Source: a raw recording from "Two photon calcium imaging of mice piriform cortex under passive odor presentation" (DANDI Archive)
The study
Pyramidal neurons of the piriform (primary olfactory) cortex were imaged by two-photon microscopy in head-fixed mice passively receiving odours. Ten odours were each given 8 times, one per 30 s trial. The collection was made to address how the neuronal population represents different odours.

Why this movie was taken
It is one trial of the series, trial 6 of 80, with odour number 6 (chemical not named), in adult male mouse 164 (genotype listed as tdTomato +/-). It was not selected for what it shows and may be uneventful. The single greyscale panel shows jGCaMP7f, a calcium indicator that brightens when a neuron is active, in the second of three imaging planes. The round field dims towards its edge. There are 136 frames at about 4.5 per second, 0 to 29.91 s. Baseline runs to about 10 s, when the odour is delivered according to the protocol; its duration is not stated. Scale is not recorded. The images are motion-corrected and come from a compressed 8-bit demo video in which the brightest cells saturate; contrast is fixed (gamma 0.8), and the picture may be rotated or mirrored.

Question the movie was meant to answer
Does fluorescence of neurons in this plane change during the trial, in which cells, and how does any change relate in time to odour delivery?

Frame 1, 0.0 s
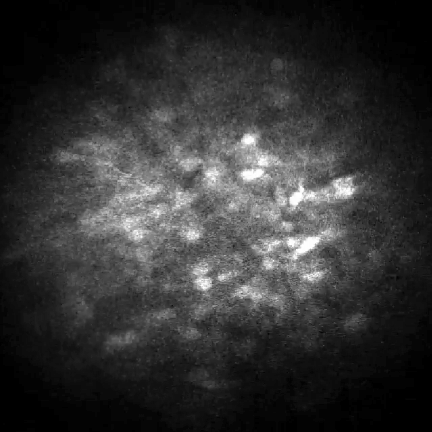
The piriform cortex is being filmed before any odour arrives, when its neurons are expected to fire only sparsely. From other work, mitral and tufted cells of the olfactory bulb contact pyramidal-cell dendrites in the superficial layer. Each pyramidal cell pools input from many glomeruli, excites other pyramidal cells through recurrent axons, and is held back by local inhibitory interneurons. An odour therefore usually recruits a small, scattered ensemble rather than a patch of tissue. The delivery at about 10 s tests which neurons in this plane join the ensemble for odour 6.

When spikes let calcium into a neuron, jGCaMP7f binds it and brightens. At 4.5 frames per second, the signal sums bursts over several hundred milliseconds and cannot resolve single spikes.

Rounded somata, including a close pair below the centre, lie among elongated profiles that are probably obliquely cut cells or dendrites, within a diffuse glow of neuropil and out-of-focus cells. A few cells already saturate, so further rises in them could be hidden. One frame cannot separate ongoing firing from high indicator expression or raised resting calcium, and dim cells may simply be quiet. This frame is the baseline against which later changes must be judged.

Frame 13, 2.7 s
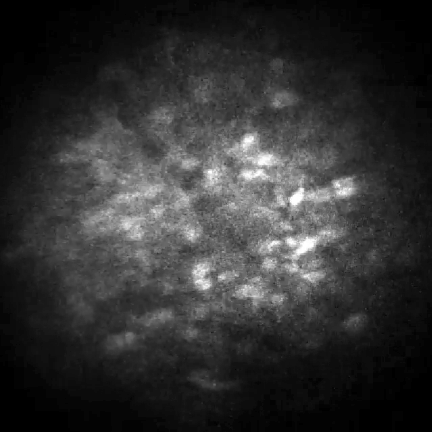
Before the odour, a few scattered neurons already change calcium, probably through spontaneous firing. A faint soma near the upper edge of the cell group brightens from about 0.7 s, peaks near 1.8 s and has begun to fall by 2.7 s, the fast rise and slower fall expected of a spike burst. The middle cell of the bright upper trio rises by about 0.9 s and remains above its starting level, while the cell just below it has dimmed by 2.7 s. The upper member of the close pair also brightens early and stays up, whereas its lower partner slowly fades.

In other awake mice, piriform neurons fire spontaneously at a mean of about 3 Hz, with population spiking decoupled from breathing (PMC5438247), so ongoing bulb and recurrent drive are likelier sources than a breathing rhythm. A jGCaMP7f signal held for two seconds would need repeated spikes.

A fine process in the left neuropil fades gradually, which could be calcium decaying after an earlier burst or a slight change of depth. The dark, unlabelled band nearby, probably a blood vessel or its shadow, keeps a nearly constant contrast, which gives depth movement little support. None of these changes can be odour-evoked, so they show how active this baseline is.

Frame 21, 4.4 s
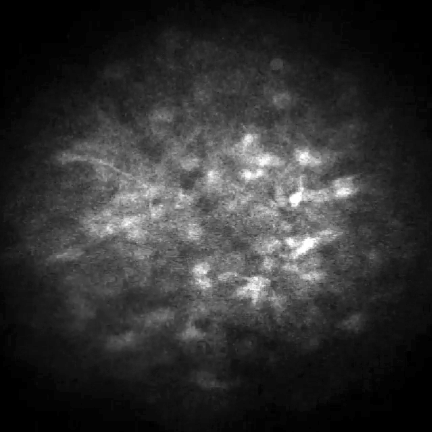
Several neurons brighten together between about 3 and 4.4 s, most probably a bout of spontaneous firing well before the odour. A soma beside the bright upper trio, almost lost in the neuropil at 2.7 s, starts to rise at about 3.8 s and is bright by 4.2 to 4.4 s. Thin processes running from it begin to show at the same time, as calcium would make them do if spikes invaded the cell's own dendrites. The trio and the saturated cell below it keep their form, so local calcium entry fits better than a depth shift.

A star-shaped neuron below the lower right cluster gains even more area, climbing from about 3 s, and a soma near the lower edge of the cell group starts to rise too. Climbs of a second or more are slow for one burst and suggest spikes adding up.

The fine process in the left neuropil reappears within about half a second near 4 s, and a streak below it brightens. The dark band shows no clear change in contrast, so calcium entering active dendrites or axons explains these better than tissue moving in depth, although a small shift cannot be excluded. Recurrent excitation or shared bulb input could make such separate cells fire close together.

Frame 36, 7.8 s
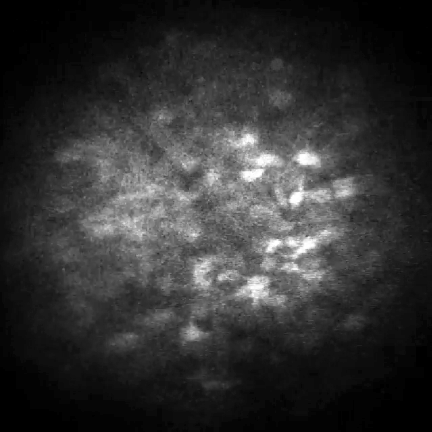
The neurons still have no odour to respond to, and the bout of spontaneous firing peaks and then begins to subside. The soma right of the upper trio is very bright by 4.9 s and lights two thin processes around 5.1 s, so calcium has probably spread from its soma into its dendrites; the processes then dim before the soma does. The star-shaped neuron below the cluster reaches its peak near 6 s and stays bright, while the soma near the lower edge is still climbing at 7.5 s. A small soma in the left neuropil also rises, peaks at about 5.8 s and declines. Repeated firing, or slow clearance of a large calcium load, would sustain the longer signals.

The fine process in the left neuropil persists to about 6.6 s, then largely fades by 7.8 s. Its quick rise and slower loss resemble a calcium transient, and the dark band beside it does not sharpen as it fades, so a return to another depth is not well supported.

The close pair loses its two-soma outline and becomes a C shape as its lower member dims. The small cell to its right shows a dim centre, as expected when a section passes through a nucleus that excludes jGCaMP7f. In the lower right cluster, an arc-shaped rim only begins to brighten towards 7.8 s.

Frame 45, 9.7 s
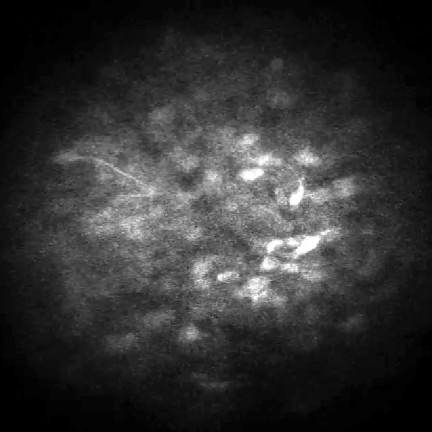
Just before the odour, a second spontaneous bout seems to run through scattered neurons and fine processes. The fine process in the left neuropil is faint at 8.0 s, brightens from about 8.6 s and is sharp by 9.3 to 9.7 s. Its outer and middle parts gain over the same half second, and only the innermost stretch lags a little. This near-simultaneous rise fits spikes carrying calcium into a dendrite or axon; a tilted process entering focus remains possible, but the dark band beside it barely changes.

Two cells change strongly. The saturated soma below the upper trio gains a tapering extension by 8.9 s, and the elongated neuron in the lower right cluster brightens into a continuous tapered body by 9.1 s. Both look like pyramidal somata with a proximal dendrite, probably loaded with calcium by a spike burst. A small profile below the cluster's left member rises steeply from 8.9 s, and the neuron right of the close pair brightens with it.

The soma right of the trio dims smoothly, as if its firing had eased and calcium were being cleared. These changes began before the nominal 10 s delivery, so they should not be credited to the odour, and they warn that rises near 10 s can be spontaneous.

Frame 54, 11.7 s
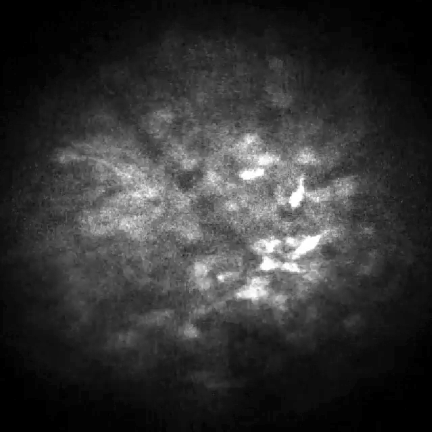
The odour should now be reaching the bulb and cortex, and the first candidate responses appear. The left member of the lower right cluster, steady through the whole baseline, begins to rise at about 10.4 s and plateaus by 11.3 s. The profile lower in the cluster brightens further, although its left part had already started before delivery. At about 11.3 to 11.7 s the left neuropil brightens over a broad area, as synaptic drive and back-propagating spikes filling many dendrites would make it do. In other mice, piriform spiking peaks within 50 to 100 ms of inhaling an odour (PMC5438247), so lags of 0.4 to 1.7 s leave room for the valve, airflow, the next sniff and the indicator.

The dark band looks sharper at 11.1 to 11.7 s, but mainly because the labelled tissue beside it brightens while the band itself hardly changes. That supports activity in the neuropil rather than a focus change. A thin oblique process also appears beside the cells below the cluster, probably a dendrite filling with calcium.

The neuron right of the close pair dims, so its pre-odour brightening did not persist. The tapered neuron and the soma below the trio stay saturated and could hide further rises. One trial cannot separate these gains from another spontaneous bout, but their timing makes an odour response plausible.

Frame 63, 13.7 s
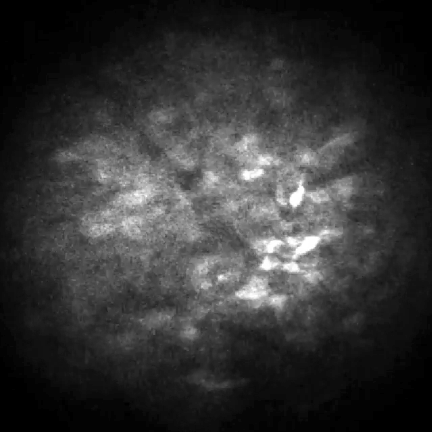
Between about 2 and 3.7 s after nominal delivery, the broadest brightening so far reaches its plateau, the best population-level candidate for an odour response in the movie up to this point. The left neuropil stays about 8% above its pre-odour level, with smaller gains in the neuropil above the upper trio. A diffuse patch around the inner end of the fine left process peaks near 12 s and falls quickly, while a profile just below it, nearer the centre, climbs from 11.7 s and keeps brightening. Dendrites driven by bulb and recurrent synapses would give such a spread-out signal.

An elongated profile beyond the soma right of the upper trio is the clearest new cell-like gain: faint at 12.0 s, it peaks at about 13.1 s with nearly double its former brightness. It may be a dendrite or an obliquely cut cell filling with calcium during odour-driven firing. In other mice, piriform odour responses rise over about half a second (PMC5438249), so this gain is somewhat slow and could sum several bursts.

The fine left process is lost by 13.7 s, through calcium clearance and the brighter tissue around it. The dark band does not sharpen further, and the thin process below the cluster stays visible. The cluster candidates remain bright without a further rise, as sustained spiking would keep them, but saturation prevents a firm reading.

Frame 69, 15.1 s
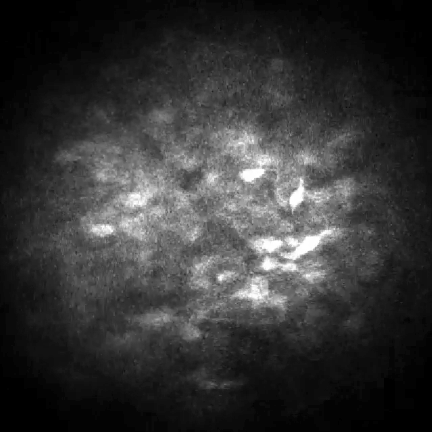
The raised activity after the odour continues, and several neurons give new cell-like gains 4 to 5 s after nominal delivery. In the left neuropil, the small soma that brightened near 5.8 s rises again, from about 13.5 s, and is distinct by 14.0 to 14.6 s. The profile above it, nearer the centre, which had been climbing since 11.7 s, becomes compact and bright. The upper trio's lowest cell fills out by 14.6 s, diffuse tissue beside the trio's uppermost cell brightens at about 14.4 s, and the cluster's left member starts a second rise at the end.

A few spike bursts could produce rises over half a second. In other piriform recordings, activity carried odour information for several seconds after the odour ended (PMC5438249), so recurrent excitation or an odour-offset response could place gains here. Spontaneous firing could too, and the odour's duration is unknown.

The elongated profile beyond the trio declines smoothly after its quick rise, as expected of calcium clearing after a burst. Tissue below the cluster, where thin processes run, brightens in step with the somata, so these may be dendrites or axons of active cells. The dark band loses a little contrast as its own signal rises slightly. That is a weak hint of defocus or added glow, not enough to explain the separate somatic rises.

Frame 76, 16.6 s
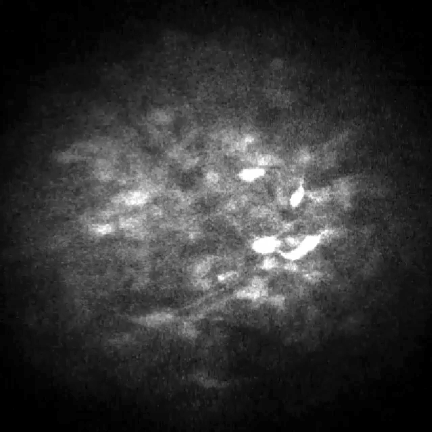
The left member of the lower right cluster gives the strongest cell-like gain of this interval, probably a further spike burst loading its soma with calcium. Its second rise, under way at 15.1 s, fills out into a compact, saturated soma by 16.0 s and holds to 16.6 s, well above the plateau it had kept since just after the odour. The two small profiles just below it change little or dim slightly, so a general brightness change cannot explain the rise. At about 6 s after nominal delivery, recurrent drive, an odour-offset response or spontaneous firing all remain possible.

A curved process between this cell and the tapered neuron brightens at the same time. It may be a dendrite of either, filled by the same burst; nearness does not show that the two cells are connected. Thin parallel processes beneath the cluster become traceable from 15.3 s and are clearest at 15.7 to 16.6 s, with a diffuse patch at their far end. They are probably dendrites or axons sharing the activity, although a small change of depth would also reveal them.

The small left soma reaches its peak at about 16.0 to 16.2 s and has only begun to dim by 16.6 s. A rise over some two and a half seconds suggests repeated spikes, and the slight loss is what the start of calcium decay would look like. The spindle-shaped soma's dendrite dims a little.

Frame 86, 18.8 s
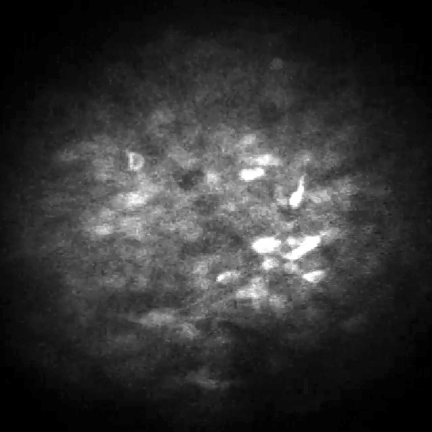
A previously inconspicuous neuron in the left neuropil gives one of the clearest soma-shaped gains of the trial, probably calcium from a spike burst. It is still at baseline at 17.3 s, starts at 17.5 s, is a sharp ring by 18.2 s, and is only slightly dimmer at 18.8 s. The dark centre fits a nucleus that excludes jGCaMP7f, with the indicator reporting calcium in the surrounding cytoplasm. A rise within about half a second suits the indicator, but about 8 s after nominal delivery it is not tightly tied to odour onset.

Other cells join within the same second. A small profile below the tapered neuron brightens from about 17.7 s and nearly saturates by 18.8 s, the upper trio's middle cell rises at 18.6 s, and a soma in the lower left neuropil starts a slow climb. Such loose synchrony between separated cells could come from recurrent excitation or shared input.

Movement explains this less well. Unlabelled dark spots and the vessel-like band stay in place with steady contrast while these separate cells rise. The tapered neuron's curved process is dimmer and the spindle-shaped soma's upper process brighter, changes that calcium or a small tilt could give. A smooth decay of the ring would favour firing further.

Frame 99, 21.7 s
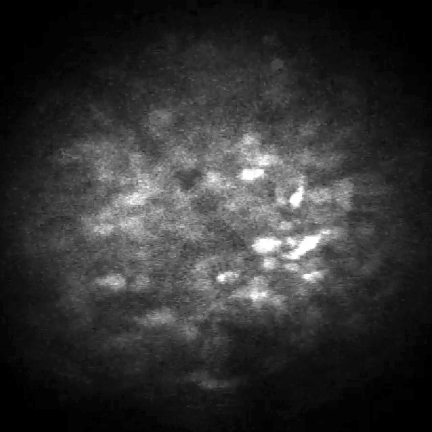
The ringed neuron in the left neuropil loses its signal much as jGCaMP7f should after a burst. It falls smoothly from 18.8 s to near baseline by 21.7 s, with a time constant of about 2.7 s, after a rise of half a second. This quick rise and slow fall favour calcium entry and clearance over a cell drifting through focus. It is slower than the indicator's half-decay of about 0.3 s to weak, brief stimuli in other tissue (PMC10060165), so a large calcium load or trailing spikes probably slow it.

A soma in the lower left neuropil is the main gain, half risen by about 19.7 s, distinct by 20.4 s and still bright at 21.7 s, with a dimmer neighbour beside it. The climb lasts several seconds, so repeated spikes adding up fit better than one burst; slow refocusing is the alternative. Some 10 s after nominal delivery, it has no clear link to odour onset.

The small left soma gives a minor second rise near 20.6 s and falls again, the sort of brief event expected of spontaneous firing. The small profile below the tapered neuron dims, so its earlier brightening was transient. Across the field, brightness falls back towards its pre-odour level as many of the raised cells, processes and patches of neuropil decline together.

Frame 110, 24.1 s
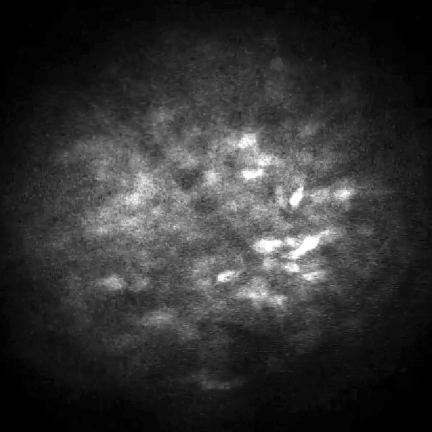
Two neurons gain signal over these 2.4 s, but 12 to 14 s after nominal delivery neither gain is timed to odour onset. The uppermost cell of the upper trio, which had faded slowly since the start, brightens within about half a second at 22.2 s and stays bright, while its two neighbours hardly change. A rise confined to one member of so tight a group points to a spike burst in that cell rather than a change of brightness or depth.

A profile to the right of the spindle-shaped soma builds more slowly, from about 22.5 s, into a compact bright spot by 24.1 s, with a faint thin process running outward. This site was bright at the start of the trial and had faded, so it is probably the same cell or dendrite becoming active again. The slow build would need repeated spikes, and refocusing remains possible.

The spindle-shaped soma's upper process dims, as calcium clearing from a dendrite would make it. The lower left soma reaches its peak near 22.8 s and has dimmed only modestly by 24.1 s, so its signal has lasted several seconds, longer than a single brief burst would normally sustain. The neuron right of the close pair starts to brighten from about 23.7 s. These unrelated times suggest sparse, ongoing firing rather than a coordinated response.

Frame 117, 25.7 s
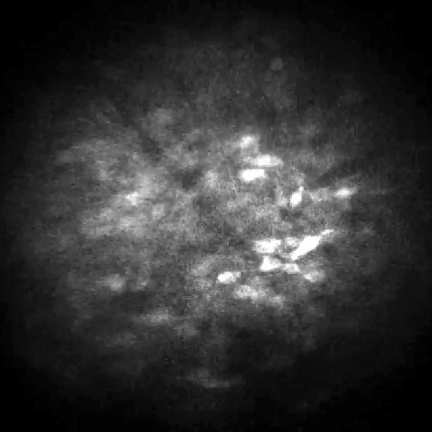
Two neighbouring neurons give the clearest gains, probably calcium from spike bursts. The small profile just below the left member of the lower right cluster brightens from about 24.6 s and is saturated by 25.3 to 25.7 s, while the left member does not brighten. This is the same profile that rose steeply just before the odour and then faded, so it appears to fire again with no odour onset to prompt it. The neuron right of the close pair climbs over the same second or so into a bright oval body. Rises over half a second to a second and a half, and sustained signals, fit repeated spikes. At nearly 15 s after nominal delivery, spontaneous or recurrent drive is likelier than a direct response to odour onset.

The upper trio again changes unevenly: its lowest cell brightens late in the interval, its middle cell becomes a distinct elongated body by 25.7 s, and the uppermost dims after its burst. Different cells firing at different times would do this without any tilt of the section. The tapered neuron's outer process is clearer and the spindle-shaped soma is dimmer, again mixed changes rather than one shared shift.

The lower left soma continues to dim gradually, as expected of calcium being cleared after sustained firing.

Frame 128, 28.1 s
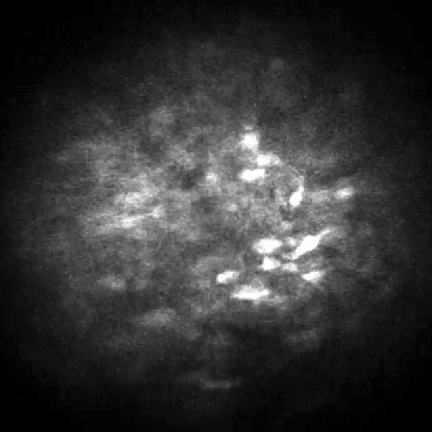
An elongated neuron just beneath the lower right cluster gives one of the better-supported calcium rises of the trial, probably from repeated spikes. It is diffuse at 25.7 s, brightens by 26.1 s, forms a compact, nearly saturated body by 26.6 s and holds to 28.1 s. A small profile below the tapered neuron rises over the same half second, as it did near 18 s. The upper trio and most of the cluster keep similar outlines, so local bursts fit better than a large depth shift. At about 16 s after nominal delivery, spontaneous or recurrent drive is likelier than a direct response to odour onset.

From about 27.5 s many cells and processes brighten together, almost as widely as in the seconds after the odour. The spindle-shaped soma regains its upper process, the trio's uppermost cell fills out and a process above it appears, the cluster's left member brightens again, and the left neuropil shows sharp oblique streaks. Recurrent excitation could fire scattered neurons in such a bout without an odour. Body movement shifting the tissue could also reveal several processes at once, but the dark, unlabelled band keeps its contrast, so firing is favoured.

The profile below the left cluster member stays bright, and the neuron right of the close pair begins to dim slightly.

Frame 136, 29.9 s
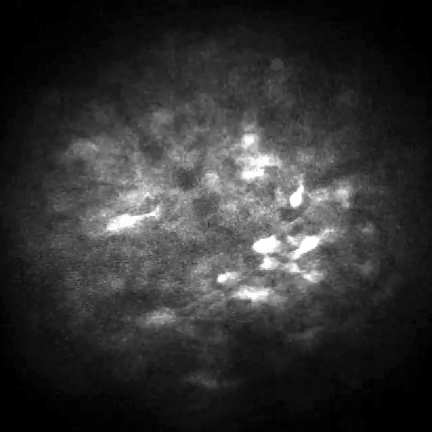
A pyramidal-like neuron in the left neuropil gives the largest gain of the trial's end, probably repeated spikes loading its soma and proximal dendrite with calcium. One of the oblique streaks seen at 28.1 s was its first appearance: it brightens steadily from then on, shows a tapering process by 29.0 to 29.2 s and has a saturated body by 29.9 s. The soma and its process gain together over some two seconds, which suits accumulating spikes and calcium shared between soma and dendrite. A tilted cell entering focus could look similar.

The bout that began near 27.5 s is still present. The trio's uppermost cell stays bright, the process above it dims only a little, the cluster's left member returns to saturation by about 28.4 s, and thin processes beneath the cluster become traceable again by 29.2 to 29.7 s. Some contribution from a small shift in depth cannot be excluded.

Nearly 20 s after nominal delivery, these gains are unlikely to be an odour-onset response. Across the trial, scattered cells changed at different times. The broad brightening at 11 to 13 s is the best candidate for a response to odour 6, but a bout almost as wide occurs here without an onset. Only the repeated trials of odour 6 could show which is reliable.

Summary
In piriform cortex, known from other work, pyramidal neurons pool bulb input from many glomeruli, excite one another recurrently and are restrained by inhibition, so odours recruit sparse, scattered ensembles. jGCaMP7f reports their spike bursts as calcium rises.

Before the odour, individual neurons already seemed to fire. A soma beside the upper trio, with its processes, and a star-shaped neuron below the cluster brightened at 3 to 5 s; the tapered neuron, a small cluster profile and a fine left process followed at 8 to 9.5 s. After nominal delivery at about 10 s, the cluster's left member rose from 10.4 s and the left neuropil brightened broadly, by about 8%, at 11.3 to 12 s. Later gains were scattered: an elongated profile (13 s), a small left soma (14 to 16 s), the cluster's left member again (16 s), a ringed left neuron (18 s), a lower left soma (20 s), an elongated neuron beneath the cluster (26 s) and a pyramidal-like left neuron (28 to 29.9 s). Most rose fast and faded slowly, and the unlabelled vessel-like band changed little, so calcium explains them better than tissue moving in depth, though small shifts remain possible.

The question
The movie answers this partly. Fluorescence clearly changes in individual cells, both before and after the odour. The best candidates for a response are the cluster's left member, steady for 10 s and then rising 0.4 s after nominal delivery, the broad left neuropil step about 1.5 s after it, and the elongated profile that peaks 3 s after it. Together they make the widest brightening up to that point, and field brightness stays raised for several seconds, peaking near 15 s. However, spontaneous bouts at 3 to 5 and 8 to 9 s recruit other cells, and a bout almost as wide starts at 27.5 s. An odour 6 response is therefore plausible but not proved by one trial, and saturation or unseen depths could hide more of it.

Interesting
1. The cluster's left member rises in steps at 10.4 to 11.3, 14.6 to 16.0 and 27.9 to 28.4 s. The first could be odour-driven and the others recurrent, offset or spontaneous; confidence is moderate that it fires, low for the cause. Unsaturated raw traces, aligned to odour onset and offset across the eight repeats, could tell.

2. Rises tend to gather in bouts, near 4, 8.5, 11.5, 18 and 28 s, with different cells each time. Recurrent excitation, or arousal and sniffing changes that drive many cells, could do this; confidence is moderate to low. Odour-free trials with respiration and movement recorded would show whether such bouts are spontaneous.

3. The fine left process brightens at 4 and 9 s, its outer and middle parts rising almost together, and then fades over seconds. It may be a dendrite or axon invaded by spikes; confidence is moderate, because no calcium-independent channel rules out movement. The vessel-like band does not change in opposition. A reference channel or the neighbouring planes would test this and might find its parent cell.

